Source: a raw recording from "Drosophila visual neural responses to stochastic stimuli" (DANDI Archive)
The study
The authors image neurons of the motion-detection circuit in the optic lobe of living fruit flies shown visual stimuli. They alter ion channel expression in single cell types to ask how the timing of excitatory and inhibitory inputs affects the speed tuning of motion detection. Tm3 is an excitatory medulla input to T4, the direction-selective cells for light edges.

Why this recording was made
It is one of a set of Tm3 recordings from control flies and flies with RNAi against cacophony (a calcium channel) or slowpoke (a potassium channel). This female has cacophony RNAi in Tm3. One panel shows two-photon fluorescence (930 nm excitation) of Tm3 axons with GCaMP6f, brighter when calcium rises. The clip is an excerpt of 59.69 s (raw frames 4707-5486 of 11577), four raw frames averaged per movie frame, about 0.31 s apart at the stated 13 Hz (the series header says 3 Hz, taken to be an error). Stimulus content and times, and scale, are not stored. Frames appear already motion-corrected, so black margins or jumps may occur; stripes or uniform flicker are probably stray stimulus light. Contrast is fixed within this movie only. The clip was not chosen for its content and may be uneventful.

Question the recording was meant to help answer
How does calcium in Tm3 axons change over time during visual stimulation when cacophony is targeted by RNAi?

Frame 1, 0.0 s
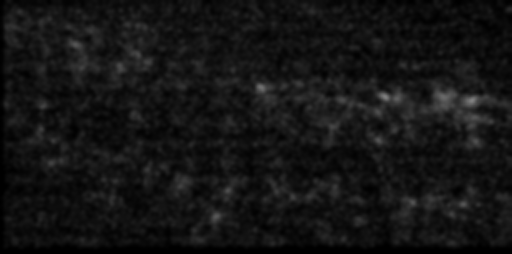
Tm3 neurons carry light-increment signals down through the fly's medulla. From other work, L1 is a major input: it is inhibited by brightening and releases less glutamate. Tm3 then depolarizes, calcium enters its terminals, and acetylcholine release excites T4 dendrites in medulla layer 10. The sign change between L1 and Tm3 needs glutamate-gated chloride channels somewhere in the circuit, but GABA receptors contribute, and removing the glutamate channel from a single L1 target does not abolish its response [PMC6845231], so relief from L1's glutamate is only part of Tm3's drive. T4 compares this fast excitation with differently timed inputs, so the time course of Tm3 output helps set which speeds T4 prefers. Cacophony is the pore-forming subunit of the Cav2-type calcium channel that supplies presynaptic calcium for release. Knocking it down could make Tm3 calcium responses smaller, slower or differently shaped, although remaining protein or other calcium channels may sustain some entry.

At this moment GCaMP6f reports low, uneven calcium: a few brighter spots lie along a broken band, with fainter ones in a second, roughly parallel row and scattered elsewhere. These are probably axonal swellings and terminals of several Tm3 cells in different columns, the rows perhaps marking separate arbor levels. Brighter spots could reflect higher calcium, but equally more indicator or better focus. A single frame cannot separate rest from a response, and without a control fly the dimness cannot be credited to the knockdown.

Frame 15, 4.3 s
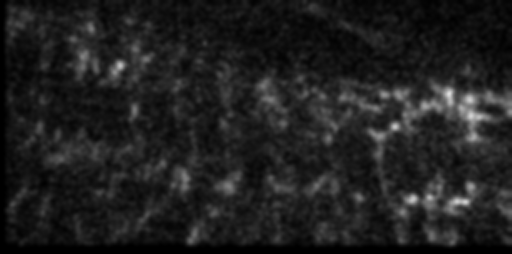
Many Tm3 neurites raise their calcium almost together. After nearly four seconds of weak fluctuation, GCaMP6f brightens sharply between 3.7 and 4.3 s in both rows of swellings and in the patchier arbors at the far end of the field. The neuropil between the rows brightens a little too, probably from out-of-focus Tm3 neurites, but the arbor-free margin beyond the band does not, which fits calcium entering the axons better than stray light. A thin neurite running from the upper band toward the lower row now stands out, supporting the idea that the rows are arbor levels of the same axons. A faint oblique process also appears above the band, and the tissue shifts slightly as the response starts, so movement may contribute to what comes into view.

Such synchrony across columns probably reflects a shared drive, such as widespread brightening acting through L1 and other inputs, but the stimulus is unknown. If so, Tm3 still admits calcium despite cacophony RNAi, through residual Cacophony or other channels. Whether the response is weakened or slowed cannot be judged without controls.

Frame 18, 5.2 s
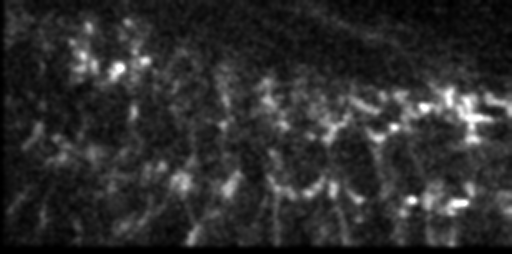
Tm3 calcium falls back briefly, then climbs above its first peak. Swellings in the near-end rows dip by about a fifth at 4.6 s, the far-end arbors less, and all are brightest at 5.2 s. A dip within about 0.3 s suggests that calcium entry slackened and pumps and buffers cleared part of the load. The rebound then suggests renewed depolarization, with new entry perhaps adding to calcium still left. Faint stray light in the arbor-free margin also drops below its resting level at 4.6 s and recovers by 4.9 s. Calcium cannot explain that, so the visual stimulus itself probably darkened and brightened, and its changes acting through shared inputs would explain why so many columns rise and fall together.

The terminals gain far more signal than the thin shafts joining the rows, but in proportion to rest the shafts also rise strongly. The terminals' greater volume may therefore explain much of the difference, without calcium entry being confined to release sites. The arbors hardly move across these frames, so focus shift is an unlikely cause of the dip. Tm3 with cacophony RNAi can apparently still raise calcium repeatedly, but averaging and GCaMP6f kinetics blur the true speed.

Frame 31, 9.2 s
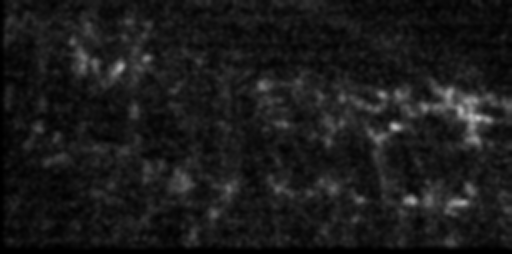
Tm3 terminals hold their calcium high for almost three seconds, then let it fall. From 5.2 to 8.0 s the strongest swellings in both rows stay high and reach their peak near 7.7 s, while the opposite-end arbors and nearby lower-row swellings weaken somewhat earlier. Between 8.0 and 9.2 s nearly all dim together. GCaMP6f usually decays within a few hundred milliseconds, so the plateau probably needs continued or repeated calcium entry. From other work, Tm3 gives transient calcium responses to 5 s light flashes [PMC6845231], so a fluctuating stimulus could be renewing the drive; altered channel balance after the knockdown is another possibility. The fall then suggests that the drive weakened and pumps cleared calcium faster than it entered.

The same swellings and connecting shaft remain recognizable as they fade, which argues against focus loss as the main cause. The neuropil between the rows darkens along with them, as out-of-focus Tm3 fluorescence would.

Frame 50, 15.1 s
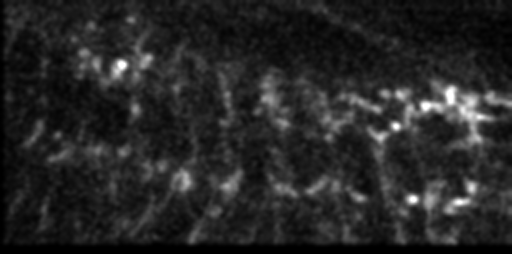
Tm3 axons return to low calcium, rest for about three seconds, then respond again. GCaMP6f has fallen close to its early level by 10.2 s and stays weak through 13.2 s, so calcium entry has slackened and pumps have cleared most of the load. Between 13.2 and 14.2 s both arbor rows and the far-end arbors brighten together, and they are stronger still at 15.1 s. Many of the same swellings recover, so the earlier decline was reversible rather than bleaching or damage. This second rise starts roughly ten seconds after the first, as a repeating light stimulus might produce, though two episodes cannot establish a cycle.

Connecting shafts and oblique neurites now brighten too, including the faint process above the band seen at 4.3 s. Their return with the terminals weakens my focus-shift explanation: calcium probably rises along the neurites as well, although small movements remain possible. Despite cacophony RNAi, Tm3 retains a repeatable calcium response.

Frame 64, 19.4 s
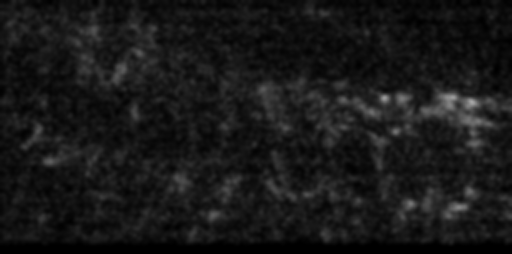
Tm3 axons repeatedly lose and regain calcium through their second episode, then GCaMP6f signal drops abruptly. The terminals in both rows are strongest near 15.7 s, fall sharply at 16.9 s, return almost to that peak at 17.2 s, sink to a lower level from about 17.5 to 18.5 s and partly recover at 18.8 s. Calcium entry therefore probably waxes and wanes under a shared, fluctuating drive. As in the first episode, activity lasting this long far outlives GCaMP6f decay, suggesting repeated entry despite cacophony RNAi.

Between 18.8 and 19.4 s most swellings and nearly all shafts fade, including the brightest far-end swelling. Loss of drive followed by calcium pumping could do this, and the indicator is fast enough. However, the fall is steeper than after the first plateau, the arbors shift as it happens, and a short process and a swelling at the far end of the lower row barely dim. Brain movement may therefore exaggerate the drop, so it should not yet be read as the true speed of Tm3 calcium clearance.

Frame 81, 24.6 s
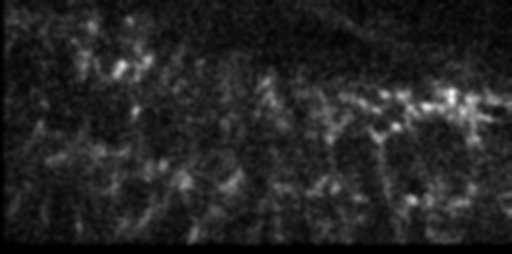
Tm3 axons rest at low calcium for about four seconds, then respond a third time. GCaMP6f falls a little further by 20.3 s and stays weak through 22.8 s. This sustained low corrects my caution at 19.4 s: movement may have sharpened the drop, but most of it was probably a real fall in calcium as entry slackened and pumps caught up.

The response starts in pulses. Swellings strengthen at 23.7 and 24.0 s and sink nearly to rest at 24.3 s; by 24.6 s both arbor rows, the connecting shafts and the far-end arbors have brightened together much more strongly. A first, brief calcium entry that lapses before a larger one would fit a shared drive that flickers on. The three onsets are roughly ten seconds apart, which strengthens the case for a repeating stimulus driving Tm3 across columns, though intrinsic or whole-brain rhythms are not excluded. The faint process above the band returns again with the terminals. That fits activity in it, but a small image shift also accompanies this rise, so movement could contribute. Calcium entry remains recruitable despite cacophony RNAi, with no obvious run-down.

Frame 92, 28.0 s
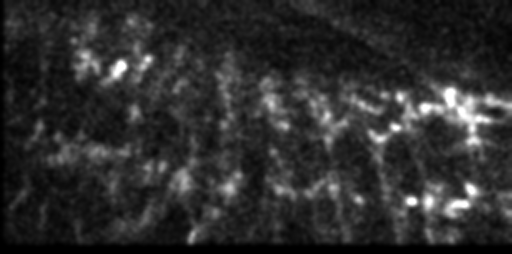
Tm3 calcium pulses rather than holding a plateau in this third episode. The rise at 24.6 s collapses by 25.2 s, returns to about the same height at 25.5 s and falls again at 25.8 s. GCaMP6f then climbs in both arbor rows and the far-end arbors to a higher peak at 26.8 s, slackens by 27.4 s, and in the near-end rows reaches the episode's highest level so far at 28.0 s. Shared troughs across columns suggest that a common drive repeatedly weakens and returns, with pumps clearing calcium between bouts. Stray light in the arbor-free margin also dips below its resting level at the 25.2 and 25.8 s troughs, so a flickering light stimulus is a likely source.

The near-end lower-row terminals gain most over the interval and stay relatively bright at 27.4 s while the upper band dims. They may admit more calcium or clear it more slowly. The troughs deepen nearly to rest early and less later, so calcium left from one bout may add to the next, though stronger drive or greater entry per bout is as plausible. Despite cacophony RNAi, entry strengthens rather than failing with repetition.

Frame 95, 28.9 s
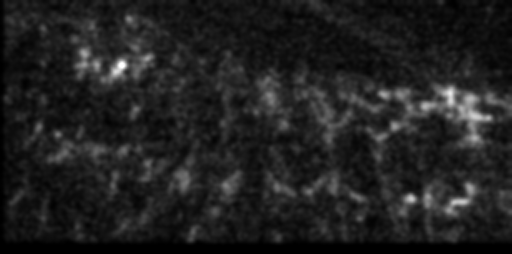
Tm3 axons hold this peak for about 0.6 s, then lose calcium together. GCaMP6f weakens only slightly in both arbor rows through 28.6 s, then drops by 28.9 s in terminals, shafts and, less strongly, the far-end arbors. A brief hold followed by a shared fall suggests that a common drive weakened, calcium entry slackened and pumps took over. The arbors keep their shape and place, so focus loss is unlikely to be the main cause, although the gaps also darken and lost stray light may add to the drop.

Near-end terminals in the upper and lower rows now fade to a similar degree, which weakens my suggestion that the lower ones clear calcium more slowly. Terminals remain above the earlier resting level, so this could be another trough or the end of the episode. The drop comes some 4–5 s after onset, roughly when the first two episodes ended, as a repeating stimulus would predict.

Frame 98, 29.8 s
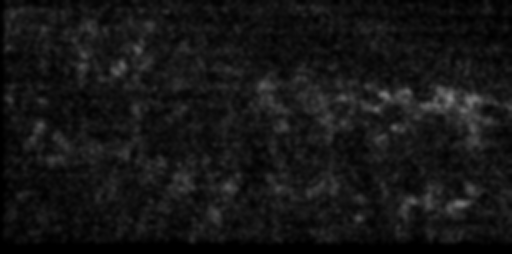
Tm3 axons now clear calcium without renewed entry strong enough to reverse the fall. GCaMP6f declines at each step from 28.9 to 29.8 s in both arbor rows, with the larger losses coming first. That slowing decline is what removal by pumps would produce once the drive has weakened, with the indicator's own decay adding to the tail. It continues for longer than the earlier troughs in this episode took to form, which favours the end of the third response over another brief pause, though a rebound remains possible.

The far-end arbors, which lagged at 28.9 s, now catch up: their brightest swelling loses most of its signal. Near-end upper terminals stay brightest, perhaps because they hold more indicator or residual calcium. Connecting shafts almost vanish, as expected for thin neurites nearing rest. Slight blurring and reshaping of terminals by 29.8 s suggests small movement, so the decay should not be read as an exact clearance rate or credited to cacophony RNAi.

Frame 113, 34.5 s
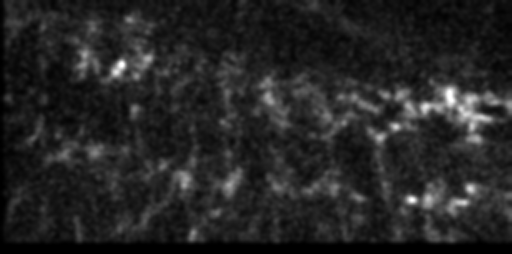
Tm3 axons rest at low calcium for about four seconds, then respond a fourth time. GCaMP6f settles to a weak, flickering level from 30.8 to 32.9 s, so the fall by 29.8 s did end the third response rather than mark another trough. Terminals rise slightly by 33.8 s, then both arbor rows, the far-end arbors and the connecting shafts brighten sharply by 34.5 s.

This onset again follows the last by roughly ten seconds. Four such onsets, with about five seconds of activity and five of rest in the completed episodes, make a timed stimulus driving Tm3 across columns more likely than an irregular internal rhythm. The strong recovery argues against run-down of calcium entry despite cacophony RNAi.

A near-end shaft is already distinct at 33.8 s, before its terminals brighten strongly. Calcium may rise there early, but a small focus shift is as likely; the sharper arbors at 34.5 s could likewise exaggerate the jump.

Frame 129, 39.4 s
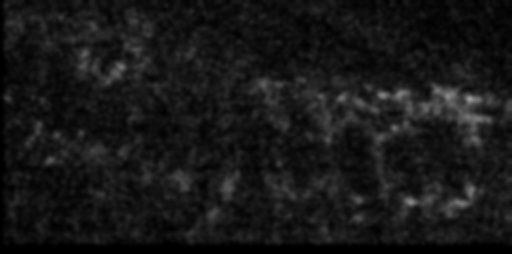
Tm3 axons sustain their fourth calcium response for about four and a half seconds, then lose it abruptly. GCaMP6f stays high in both arbor rows and the far-end arbors from 34.5 to 38.8 s but is not level: it eases near 35.4 s, builds to the episode's maximum at 37.2–37.5 s, falls back by about a fifth at 37.8 s and recovers by 38.8 s. These shared swings suggest that the drive fluctuates without lapsing for long enough to let calcium reach rest. Between 38.8 and 39.4 s terminals and shafts fade together. The near-end arbors keep their layout, so the drive probably ended and pumps took over.

Activity again lasts about five seconds, which supports a timed stimulus. This response resembles the first plateau more than the pulsing third, so the same knockdown axons can follow different time courses. Variation in the stimulus or upstream input is thus likelier than a fixed knockdown effect, though frame averaging may hide brief troughs. The far-end arbors fall as promptly as the others, so their lag at 28.9 s was not a stable property.

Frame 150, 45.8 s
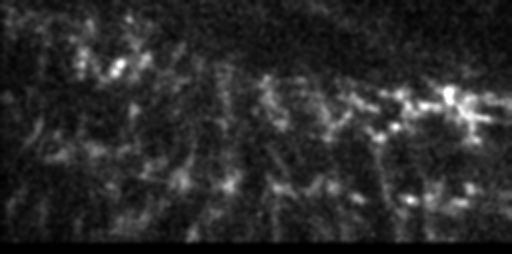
Tm3 axons clear calcium, rest for about three seconds and respond a fifth time, about ten seconds after the fourth onset. GCaMP6f declines further by 41.5 s and stays weak through 43.7 s. A small first rise at 44.0–44.3 s sinks almost to rest at 44.6 s. Both arbor rows, the far-end arbors and the connecting shafts then brighten by 44.9 s, and most terminals are far brighter at 45.8 s. The faltering start resembles the third episode's and suggests a drive that comes in bouts. A timed stimulus remains the best explanation, and calcium entry still shows no run-down despite cacophony RNAi.

The near-end shaft is distinct at 44.9 s and keeps gaining to 45.8 s along with the swellings at its ends. Calcium therefore rises in the thin neurite as well as the terminals, whether by entry along it or by spread from them; the terminals' larger signal may largely reflect their volume. Near-end upper arbors gain more than lower ones, the reverse of the third episode, so neither level is consistently the stronger responder.

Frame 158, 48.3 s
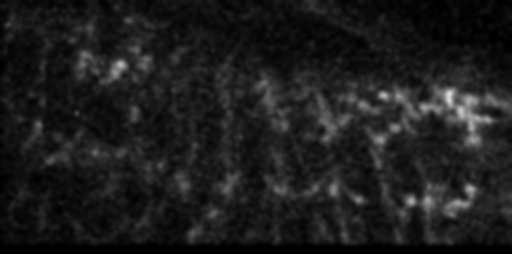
Tm3 axons continue their fifth calcium response for about two more seconds, losing and regaining calcium, before GCaMP6f drops between 48.0 and 48.3 s. Signal falls by nearly a third from 45.8 to 46.5 s, when the arbors also blur and shift slightly, so movement may deepen the dip. By 46.8 s near-end lower terminals rise above their 45.8 s level while the upper band only regains its own. The lower row thus partly catches up with the upper, so the stronger upper-arbor gain I noted at 45.8 s probably reflected timing or focus. A shallower dip follows at 47.1–47.4 s, then recovery by 47.7 s.

Near-end terminals and the brightest far-end swelling remain strong at 48.0 s, while several mid-row lower terminals have already weakened. Those columns may lose drive earlier, as a patterned stimulus could cause, though tissue shift is possible. The later drop is shared and the arbors stay recognizable, suggesting reduced calcium entry while pumps continue. Stray light in the arbor-free margin also falls well below its resting level at 48.3 s, so the stimulus probably darkened just then. Near-end terminals and shafts remain visible, and only a little over 4 s have passed since the first rise, so another trough is as plausible as the response's end.

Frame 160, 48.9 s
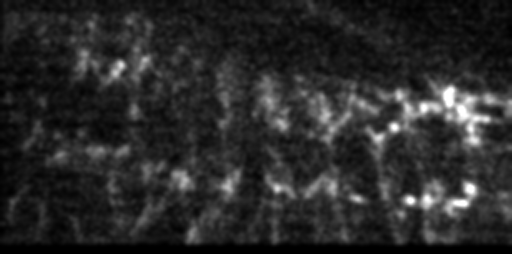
Tm3 terminals admit calcium again, so the drop at 48.3 s was a trough within the fifth response, not its end. GCaMP6f recovers slightly by 48.6 s and much more by 48.9 s, mainly in the near-end swellings of both rows. Mid-row lower terminals, which had dimmed early, also regain signal. A brief lapse in a shared drive, then renewed depolarization and calcium entry, would explain this; a fluctuating light stimulus is a likely source.

The rebound is uneven: the brightest far-end swelling gains only about a fifth, while near-end terminals gain from about half to nearly twice their trough level. Those columns may receive weaker or later drive, or hold less indicator or lie in poorer focus. The near-end shaft also gains, by about two-fifths, so calcium rises in the neurites as well as at release sites. Faint stray light brightens with the rebound too, but by far less than the swellings, so the rise is mainly calcium. Calcium entry remains promptly recruitable late in the response, despite cacophony RNAi.

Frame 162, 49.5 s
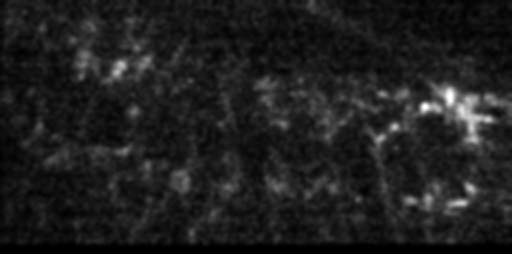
Tm3 axons lose the calcium they had just regained, so the rebound at 48.9 s lasted only a few tenths of a second. GCaMP6f slips at 49.2 s in most lower-row terminals, while near-end upper terminals hold and the brightest far-end swelling is still climbing. By 49.5 s both rows, the far-end arbors, the shafts and the oblique neurites have dimmed. The far-end columns thus rebounded later than the near-end ones, as a patterned drive reaching them later could cause, before the shared loss. A weakening drive would slow calcium entry and let pumps take over. About five seconds have passed since onset, so this is probably the end of the fifth response, though another trough is possible.

The lower terminal beside the near-end shaft nearly vanishes, and mid-row ones fade strongly, as some did early at 48.0 s, whereas near-end upper swellings keep much of their signal. Those columns may lose drive sooner, but more indicator or residual calcium could equally keep the upper swellings bright. The near-end arbors keep their layout, arguing against focus loss as the main cause. Frame averaging and the indicator's own decay still prevent this from being a clean measure of clearance under cacophony RNAi.

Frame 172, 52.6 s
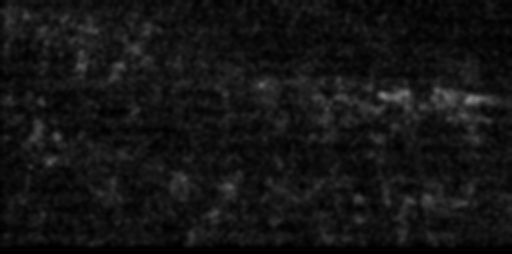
Tm3 axons finish clearing calcium and return to rest, so the drop at 49.5 s did end the fifth response, after roughly five seconds of activity. GCaMP6f falls steeply by 50.2 s in both arbor rows, the shafts and the far-end arbors, slips a little further by 50.5 s, then only flickers through 52.6 s. A quick loss settling to a low level fits calcium pumps outpacing entry once the shared drive has gone, blurred by the indicator's decay.

The near-end upper swellings that were brightest at 49.5 s lose most of their signal. Residual calcium or later drive therefore explains their lingering better than extra indicator. By contrast, a few swellings along the outer edge of that band change little and now stand out, perhaps because they hold more indicator or higher resting calcium while responding weakly. Slight reshaping of the arbors by 52.6 s means focus could contribute. This low resembles earlier rests, with no sign of calcium building up across episodes.

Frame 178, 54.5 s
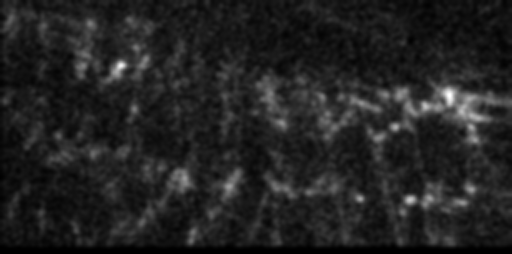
Tm3 axons rest for a little over a second more, then respond a sixth time, again about ten seconds after the previous onset. GCaMP6f stays weak until about 53.8 s, when a few terminals begin to strengthen, then jumps by 54.2 s in both arbor rows, the brightest far-end swelling and a near-end shaft, and most terminals gain more by 54.5 s. Six evenly spaced onsets strongly favour a timed stimulus, and calcium entry remains recruitable despite cacophony RNAi.

The upper band makes much of its rise by 54.2 s, while some lower terminals gain most by 54.5 s. Other lower swellings are already strengthening at 53.8 s, so this does not establish that calcium builds later at one arbor level.

The outer-edge swellings that stood out at 52.6 s stay near their usual resting brightness and then rise only modestly, while neighbouring inner swellings climb steeply. They have been among the brightest points in every rest, which fits more indicator or higher resting calcium with a weak response. The arbors keep nearly the same layout at rest and in activity apart from a small sideways shift, so a change of focus is a less likely explanation.

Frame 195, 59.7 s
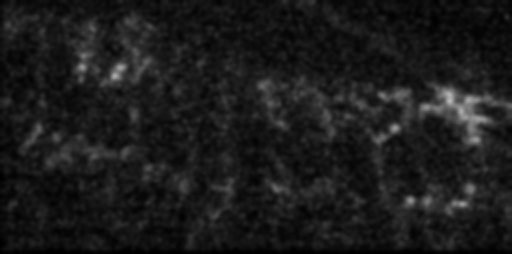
Tm3 axons sustain their sixth calcium response for about five seconds, broken by two sharp troughs, then lose much of it. GCaMP6f reaches a first peak at 55.1 s and drops by about a third at 55.4 s across both rows and the far-end arbors. It recovers through 56.3 s, then falls almost to rest at 56.9 s, the deepest trough within any established response, and is largely restored by 57.2 s. It peaks again near 58.2 and 59.1 s. Stray light in the arbor-free margin falls below its resting level at 55.4 and 56.9 s, so the stimulus probably darkened at both troughs. Tm3, which is excited by brightening, would then lose and regain its calcium entry within a few tenths of a second. By 59.7 s terminals and shafts have faded, which suggests that the drive ended and pumps took over. The timing fits earlier endings, although the clip stops before rest can be confirmed.

The brightest far-end swelling is strongest near 58.2 s, well after onset, whereas near-end lower swellings are already close to their late level at 55.1 s, so any build-up over bouts is local. At 59.7 s mid-row lower terminals nearly vanish while near-end upper swellings linger, as at 49.5 s. That repeat makes a real difference in drive or clearance more plausible, though focus and indicator level still matter.

Across six episodes cacophony RNAi leaves Tm3 with recruitable, sustained calcium; only controls could show whether its size or speed is altered.

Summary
Tm3 neurons relay brightening signals to T4. From other work, brightening reduces glutamate release from L1; with GABA receptors and other pathways also contributing [PMC6845231], Tm3 depolarizes and calcium entering its terminals drives acetylcholine release. Here GCaMP6f reported low calcium at 0.0 s, then a rise shared by both arbor rows and the far-end arbors at 4.3 s. Five more rises were under way by about 14.2, 24.0, 34.2, 44.3 and 54.2 s. Each episode lasted roughly five seconds, ending near 9, 19, 29, 39, 49 and 59 s, although rest after the sixth was not recorded.

Calcium waxed and waned within episodes: it pulsed between 24.0 and 28.0 s, stayed high with milder swings from 34.5 to 38.8 s, rebounded briefly at 48.9 s and fell almost to rest for a moment at 56.9 s. Faint stray light in the arbor-free margin was nearly steady during rests and flickered during episodes, and it fell below its resting level at several calcium troughs. A timed, flickering light stimulus therefore probably supplied the common drive, with pumps clearing calcium whenever entry slackened. Swellings gained more signal than connecting shafts, but shafts rose about as much in proportion as many swellings, so volume may explain the difference. Responses showed no steady run-down.

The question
The movie answers this partly. With cacophony targeted, Tm3 calcium becomes clearly raised within about a second, takes roughly one to three seconds to approach its peak, fluctuates for about five seconds, then falls largely within about one second. The rises at 4.3, 14.2, 24.6, 34.5, 44.9 and 54.2 s, the strong response at 48.9 s and the declines to 29.8 and 52.6 s show this best. Residual Cacophony or other calcium channels could carry the entry.

One control fly recorded in the same way also shows roughly five-second episodes about every ten seconds, with deep troughs inside them and falls of about 1–1.5 s, so this pattern is not itself a sign of knockdown. Another fly with the same RNAi has a similar ten-second alternation of steady and flickering stray light but weaker, less regular calcium, and a third shows no comparable episodes, so flies or recordings vary widely. The movie cannot show whether RNAi makes responses smaller, slower or longer: one control with unknown stimuli and its own contrast is not enough, and knockdown was not measured. Frame averaging, GCaMP6f kinetics and slight movement also blur the true time course.

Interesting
1. Episode shape varies: the first and fourth hold plateaus, while the others pulse with sharp troughs. Tm3 may be following different stimulus sequences or changing upstream gain. I am confident of the difference and moderately confident that the stimulus causes it, because stray light dims at several troughs; part of that link could be optical. Repeating an identical stimulus while recording L1 and Tm3 would separate these explanations.

2. At 49.5 and 59.7 s, mid-row lower terminals fade before near-end upper swellings. Columns or arbor levels may differ in drive, calcium entry or clearance. Confidence is low to moderate, because other endings do not clearly show this order and focus matters. Fast volumetric imaging with a calcium-insensitive marker and mapped receptive fields would test this.

3. Shafts and oblique neurites brighten with the terminals, as at 45.8 and 48.9 s. Calcium may enter along the neurite, or diffuse from terminals; small shifts or out-of-focus haze could mimic either. Confidence is moderate that shafts respond and low about the route. Faster line scans could time shaft against terminal, and blocking other channel types under knockdown could identify the route.

